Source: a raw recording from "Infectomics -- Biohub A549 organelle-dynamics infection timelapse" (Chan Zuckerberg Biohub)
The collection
Live A549 human lung adenocarcinoma cells with fluorescent reporters are filmed over time on Mantis, a combined label-free and light-sheet microscope, to follow organelles with and without flavivirus infection. With this marker there are 45 dengue fields in five wells and 9 uninfected fields in one well. Fields of one well can overlap, so they are not independent replicates.
This movie: one field of well A4, dengue virus at MOI 5. Nobody chose it for what it shows. Left: fluorescence, green = TOMM20 (mitochondria), magenta = pAL40 (viral infection reporter). The record does not describe pAL40's design; from general knowledge, flavivirus sensors of this kind are anchored in the endoplasmic reticulum and are built to enter the nucleus when cut by the viral protease. Right: label-free phase of the same field, one plane. 67 frames, 30 min apart, 4 to 37 h after infection (taking the archive's 'hours post perturbation' as the first frame); 0.227 µm per pixel. Fluorescence is a projection that may not span the cells' whole depth, shown at gamma 0.7 with fixed contrast; the brightest parts can saturate. Bleaching, drift and focus are not corrected.

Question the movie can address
Do the reporter's distribution, the mitochondria and the cells' shape or number change over this period, and if so when and in which cells?

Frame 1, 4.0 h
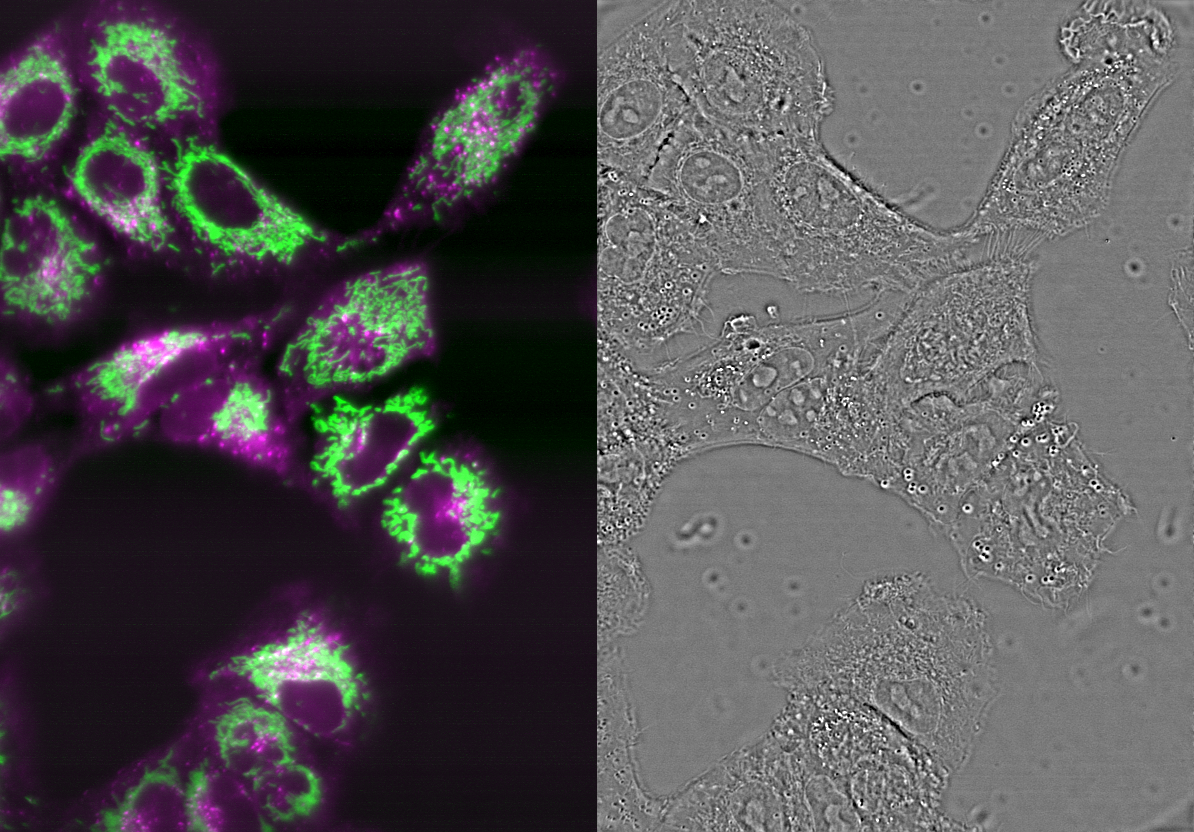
These A549 lung epithelial cells are being watched as dengue virus tries to turn their cytoplasm into a replication site. In other work, dengue enters by endocytosis, its RNA is translated at the endoplasmic reticulum (ER), and the viral protease NS2B-NS3 cuts the polyprotein there. If pAL40 works as such sensors usually do, cleavage would free it from the ER to enter the nucleus, marking infected cells. TOMM20, on the outer mitochondrial membrane, shows whether the mitochondrial network, which fuses, divides and contacts the ER, is remodelled as well.

At 4 h most cells look intact: they are spread in contacting islands, with clear nuclei and nucleoli in phase. Mitochondria form mainly tubular networks around the nucleus. Two neighbouring cells instead carry thicker, clumped, brighter mitochondria; high TOMM20 expression or stress could explain this, and such early variation cannot be assigned to infection. pAL40 lies mostly in the cytoplasm, as perinuclear haze and puncta, some perhaps in endosomes or lysosomes. Most nuclei are dim; one cell in the central island has a diffuse signal over its nucleus, possibly from cytoplasm above or below in the projection. So no cell clearly reports protease activity, as expected this early, though entry itself would be invisible here.

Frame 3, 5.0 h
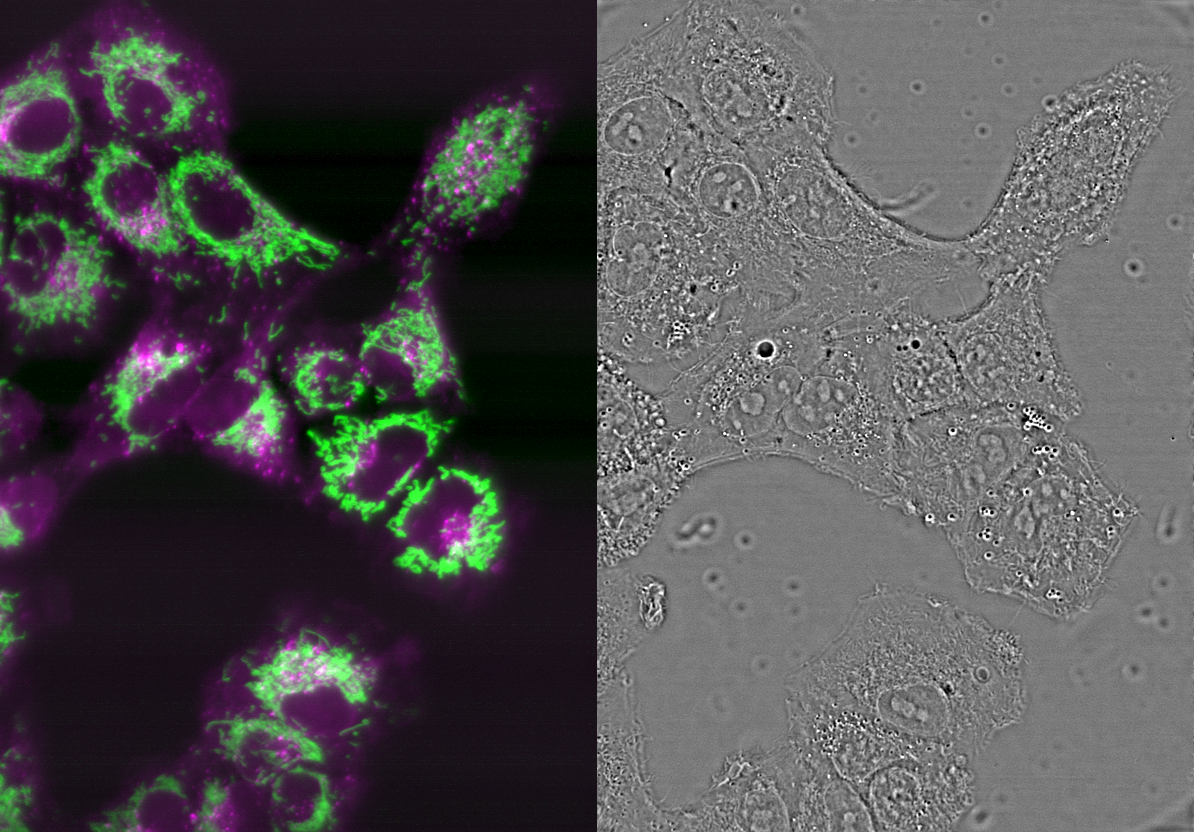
A cell in the central island has completed mitosis, so the cell cycle is still running one hour into filming, 5 h after exposure to virus. At 4 h this cell was still spread, but had no clear nucleus in phase and had mitochondria scattered across its middle, so it was probably already entering division. By 4.5 h it was a pair of small, round daughters, and by 5 h both had flattened again with reformed nuclei. Each inherited part of the mitochondrial network: TOMM20 marks short, compact pieces in the rounded pair, then longer tubules as the daughters spread, most clearly in the larger one. This rounding and fragmentation fits normal division, not cell damage.

pAL40 remains mainly cytoplasmic, including in the daughters. The haze over nuclei in the central island persists without a clear rise, so there is still no convincing sign of viral protease activity. The thick, clumped mitochondria in the two neighbouring cells also persist.

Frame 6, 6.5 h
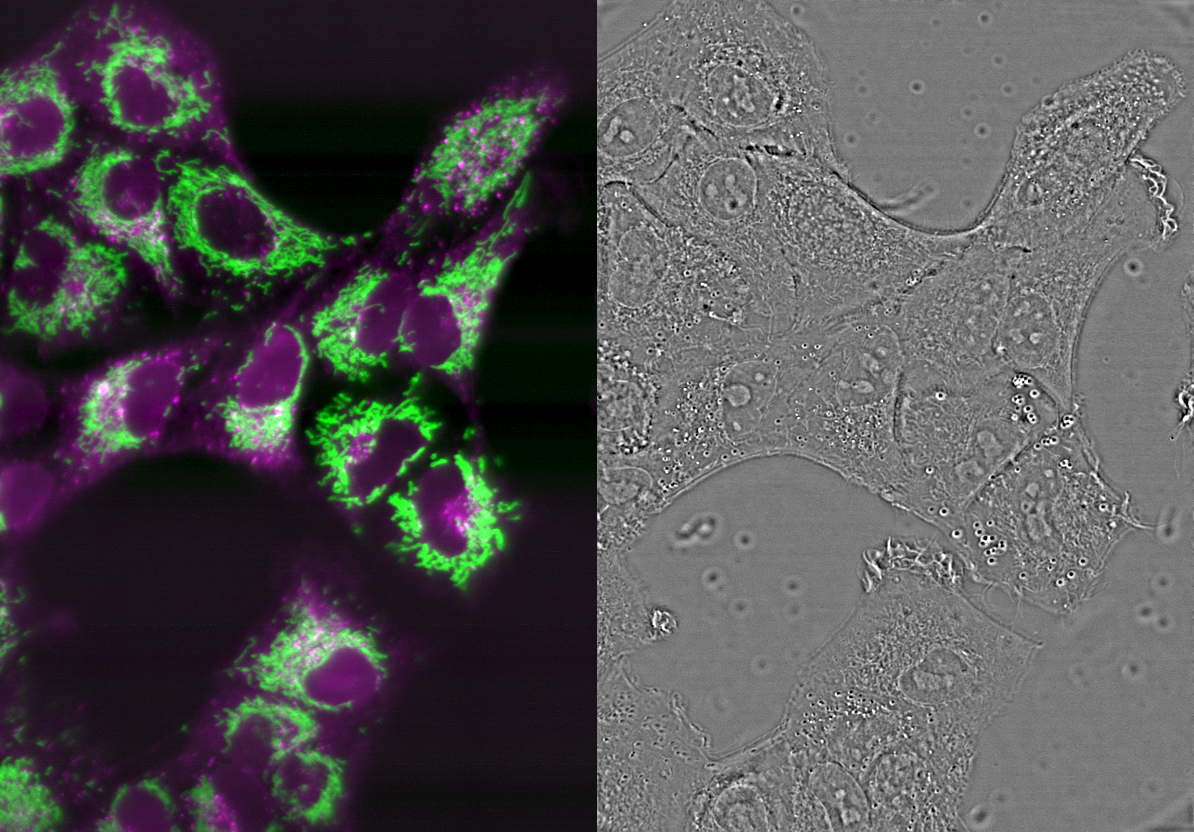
The daughters finish spreading back into the epithelial sheet: their nuclei enlarge and TOMM20 marks fuller, elongated mitochondrial networks. By 6.0-6.5 h the outer daughter sends mitochondria into a tapering extension toward the neighbouring elongated cell, probably along microtubules. Other cells are also motile. The large cell of the lower island forms a ruffled edge, probably driven by actin, facing the central island, and two central cells whose nuclei overlapped at 5 h move apart.

As those two separate, pAL40 fills one nucleus with a smooth, sharply bounded signal that now stands out from the cytoplasm. Some of the earlier haze was therefore probably nuclear, rather than only overlying cytoplasm. Similar diffuse signal in other nuclei, including the daughters', could be baseline reporter leakage or thicker nuclei in the projection, so it does not yet establish protease cleavage. The two cells with thick mitochondria keep that form without visible loss of shape or attachment.

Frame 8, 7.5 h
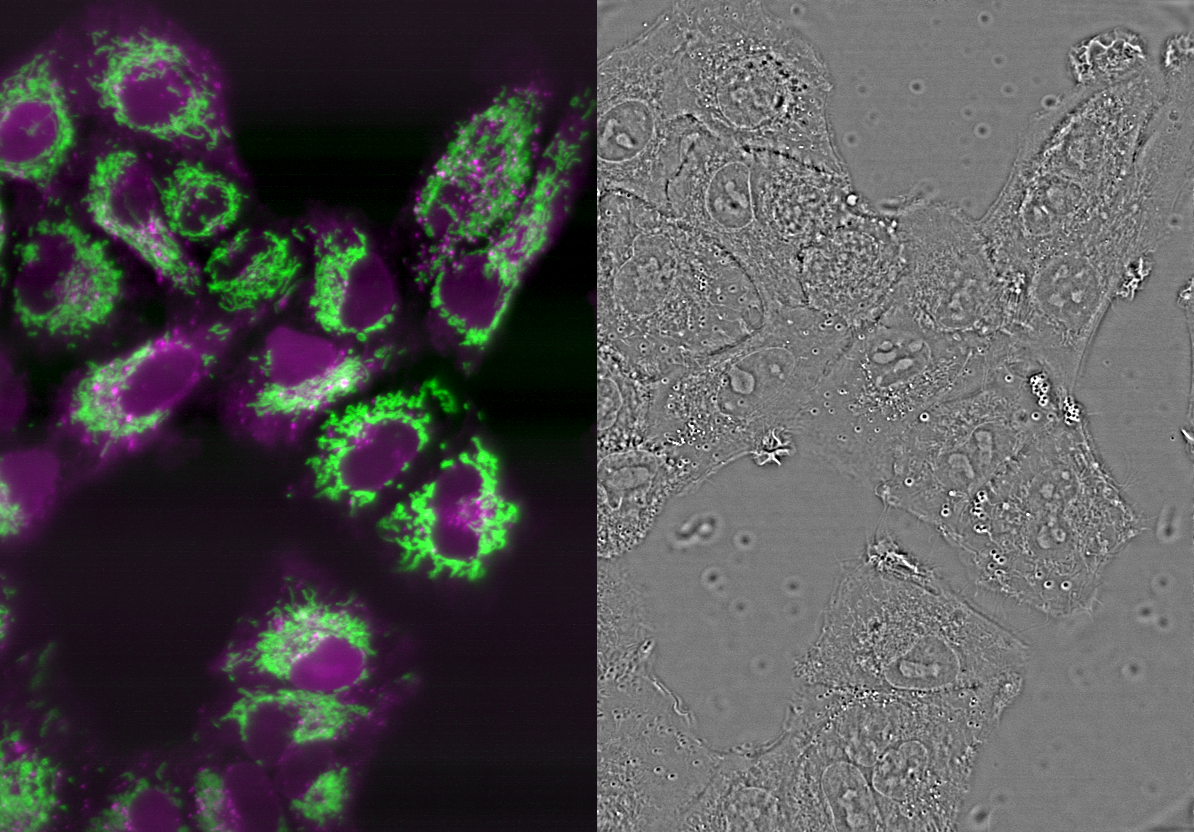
A second cell divides within this hour, so the cell cycle is still running in more than one cell 7 h after exposure. The cell at the free edge of the upper island was spread at 6.5 h but had no distinct nucleus or nucleoli in phase, so it was probably already in prophase. By 7.0 h it had rounded up, with fine retraction fibres still tethering it to the substrate and its mitochondria drawn into a compact ball. By 7.5 h two daughters lie side by side, each with a share of the mitochondria, still short and crowded. The fast rounding and prompt split fit ordinary mitosis, not virus-induced detachment.

The first pair of daughters moves apart: the outer one stretches alongside the elongated cell, while the inner one spreads toward the space vacated by the rounding cell.

pAL40 still fills several nuclei smoothly without a clear rise, so protease activity remains unproven. The thick-mitochondria pair is unchanged.

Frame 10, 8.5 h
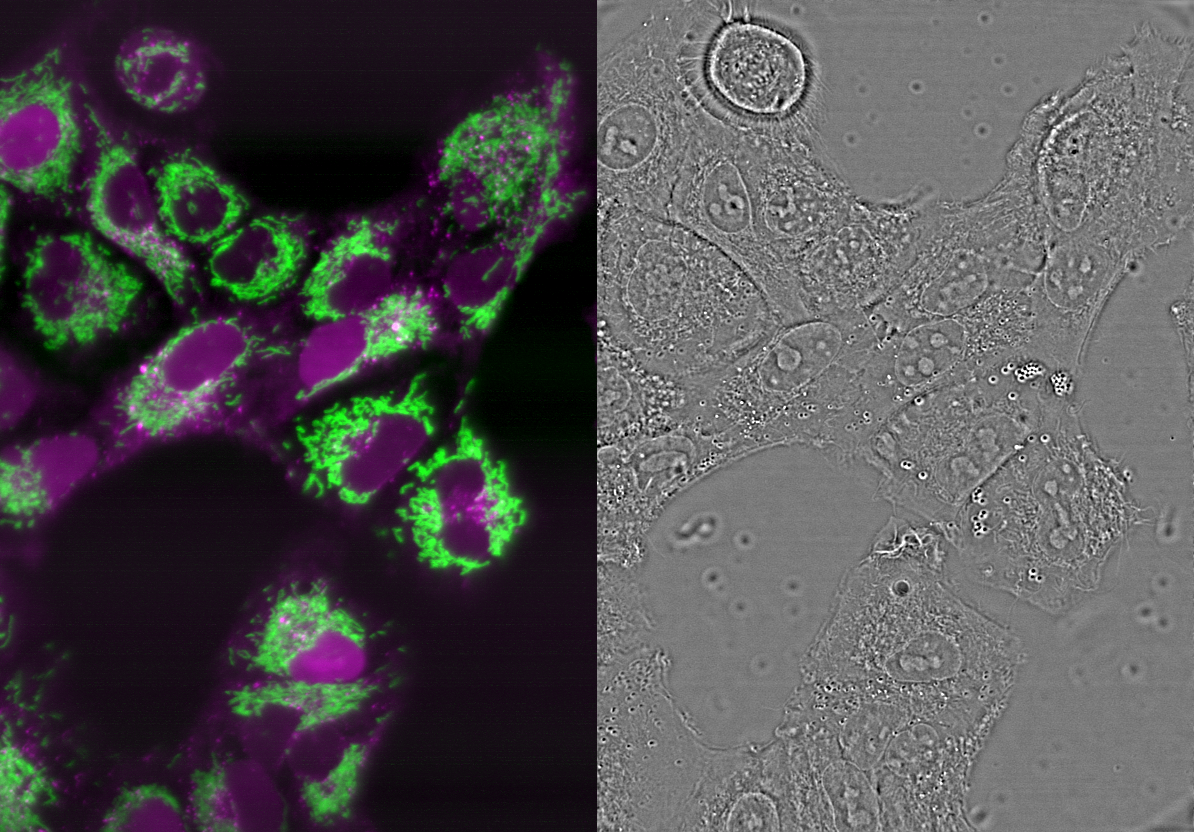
PAL40 now builds up in the nuclei of a subset of cells, the first hint that the reporter is moving there. Its smooth nuclear signal brightens stepwise through 8.0 and 8.5 h in a cell at the outer side of the upper island, and it also strengthens in the elongated central cell and the large cell of the lower island. Nearby nuclei, including those of the second pair of daughters, remain dim, so a field-wide brightness change is unlikely. Early protease cleavage could explain this, but so could changes in cell thickness or baseline leakage; the rise needs to persist.

Another upper-island cell has probably entered mitosis: still spread at 8.0 h, it is round by 8.5 h, held by retraction fibres, with its mitochondria gathered into a ring. The second pair of daughters has meanwhile flattened, with nucleoli reformed and mitochondria lengthening. One central cell with a bright nucleus swings its mitochondria to one end, probably repolarising as it moves. None of the cells with rising pAL40 shows obvious mitochondrial damage.

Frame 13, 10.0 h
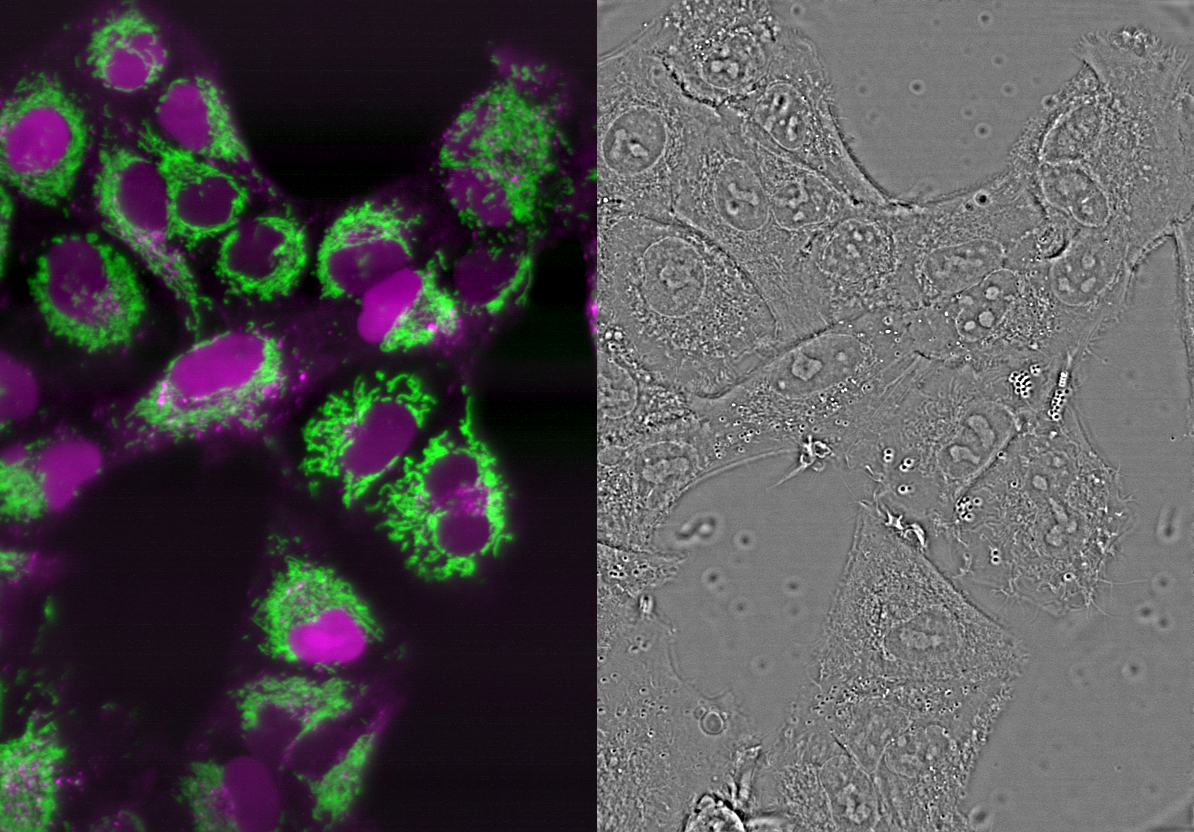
The nuclear build-up of pAL40 persists and grows, which strengthens the case for real reporter relocation. Over 8.5-10 h its signal climbs in the nuclei of the outer upper-island cell, the elongated central cell and the large lower-island cell. The repolarising central cell also brightens sharply by 10 h, but its nucleus has become smaller in outline and overlaps a neighbour's, so extra thickness may exaggerate that step. In other work an ER-anchored dengue reporter starts entering nuclei at about 8 h, but not in mock-infected cells [PMC9640912]. In this collection's uninfected fields nuclei stay darker than the cytoplasm around them. Viral protease activity is therefore the leading explanation, although nothing here stains for it.

The rounded upper-island cell did divide: two daughters are present by 9.0 h, and they flatten with reformed nuclei and lengthening mitochondria by 10 h. pAL40 fills both new nuclei within that hour, while the second pair of daughters stays dim. Division alone therefore does not fix the reporter level; the mother may have carried more cleaved reporter, or these nuclei may still be thicker. A cell cut by the lower edge also contracts and blebs at 10.0 h, probably dividing too.

Mitochondria remain tubular in the cells with bright nuclei, so no mitochondrial breakdown accompanies the rise.

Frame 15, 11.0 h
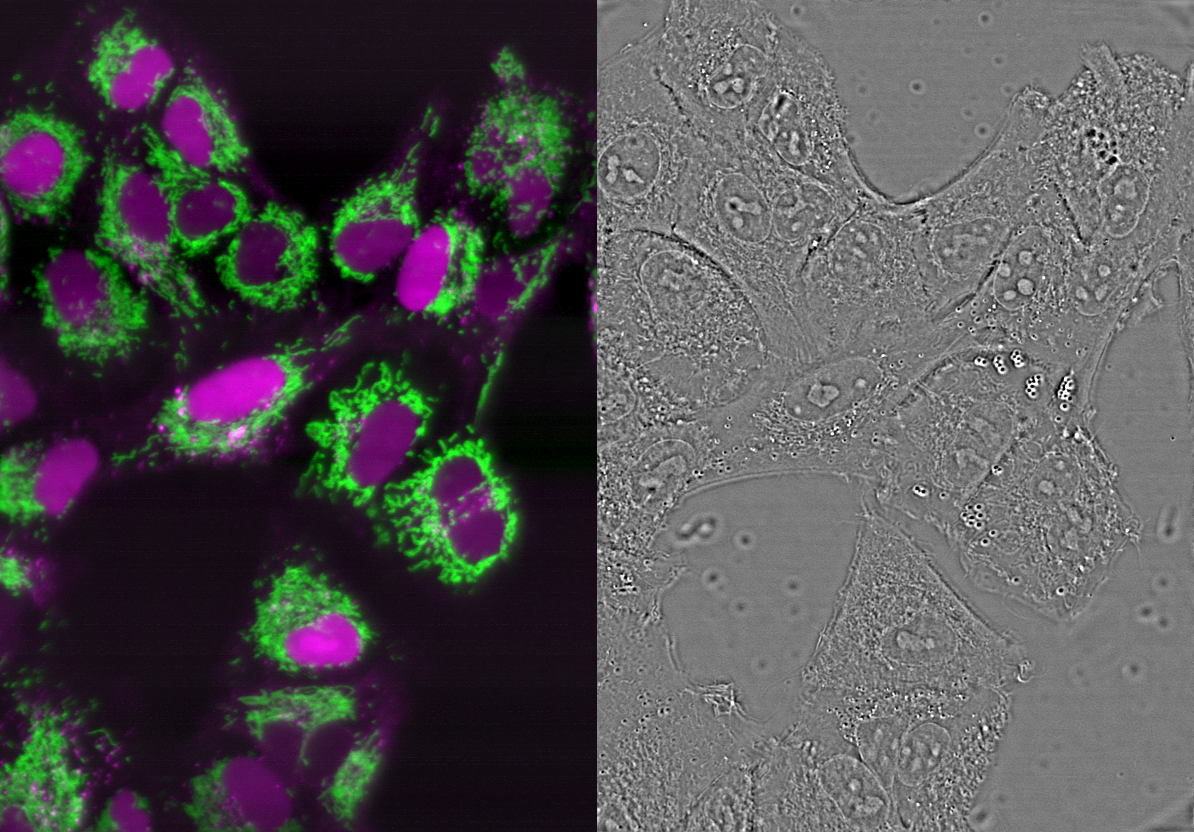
The nuclear pAL40 signal keeps strengthening and now also rises in more cells, which fits a reporter being released cell by cell rather than all at once. The elongated central cell brightens further. The repolarising cell keeps its bright nucleus after sliding clear of its neighbour's by 11 h, so overlap cannot explain its rise. Nuclei of two cells at the top of the upper island and of the thick-mitochondria pair rise more modestly, while other upper-island nuclei stay dim. Early viral protease activity remains likely, but unproven.

Mitochondria are being redistributed, not lost. The repolarising cell's lie along one flank of its turned nucleus, its neighbour sends tubules into an extension, and the outer first-pair daughter lines them up along a thin process, probably on microtubules. In the lower thick-mitochondria cell a band of mitochondria crosses the nuclear area and splits its pAL40 signal in two; mitochondria lying over one nucleus, or between two, could both look like this.

In the upper cell of the right-hand island, dark granules appear where a nucleus was visible; vesicles or a cell preparing to divide are both possible.

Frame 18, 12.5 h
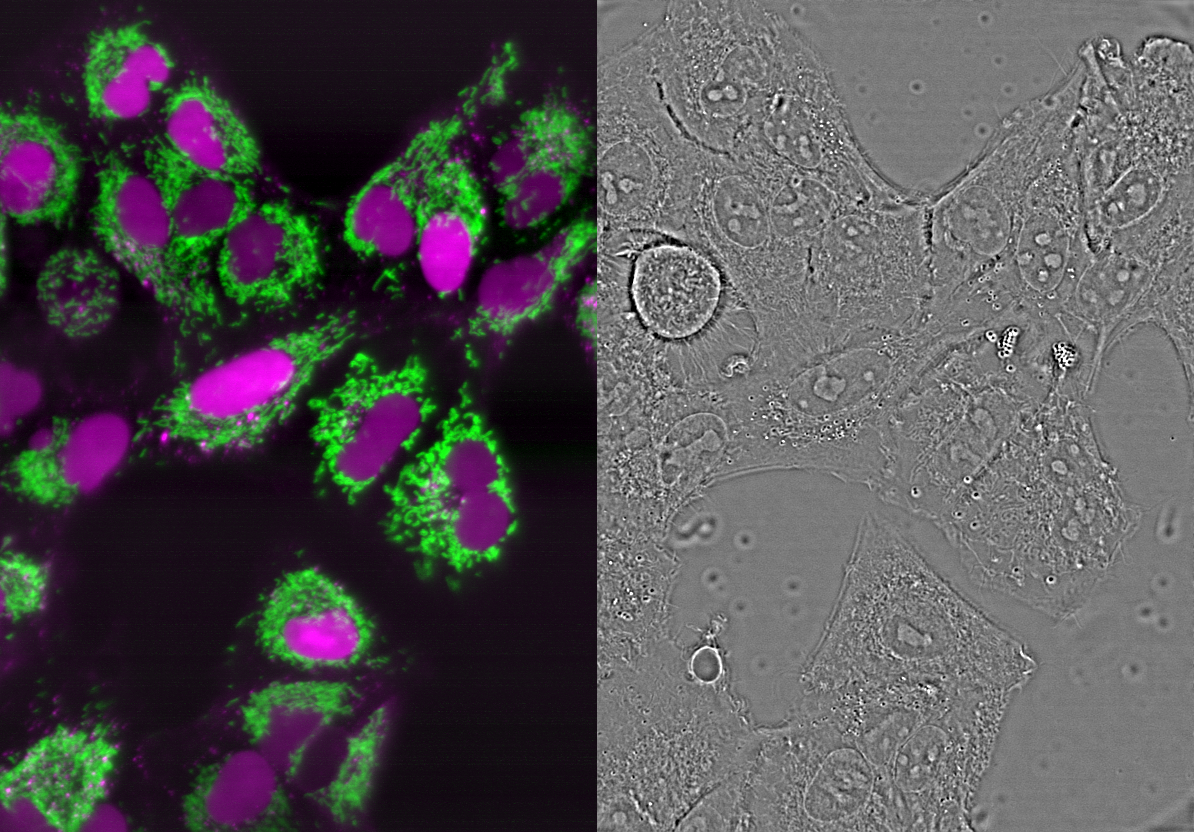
A large cell at the inner edge of the upper island enters mitosis, most abruptly between 12.0 and 12.5 h. It keeps a distinct nucleus at 12.0 h while one margin thickens, then rounds up on many retraction fibres by 12.5 h. Its sharply bounded nuclear pAL40 is gone and its mitochondria are short pieces scattered through the cell. Nuclear envelope breakdown probably released the reporter into the cytoplasm, so this loss need not reflect infection or death.

pAL40 brightens further in the repolarising cell and the two top upper-island nuclei, while neighbours stay dim, so the cell-by-cell pattern continues. The uppermost nucleus also becomes deeply notched, without other signs of damage.

The thick-mitochondria pair now carries shorter, less looping pieces, possibly from fission. The outer first-pair daughter has withdrawn mitochondria from its thin process. The right-hand island's granular cell did not round up, favouring vesicles over impending division. Two adjacent nuclei with nucleoli are now clear in it, beside one mass of mitochondria, so it is probably binucleate; pAL40 stays low in both.

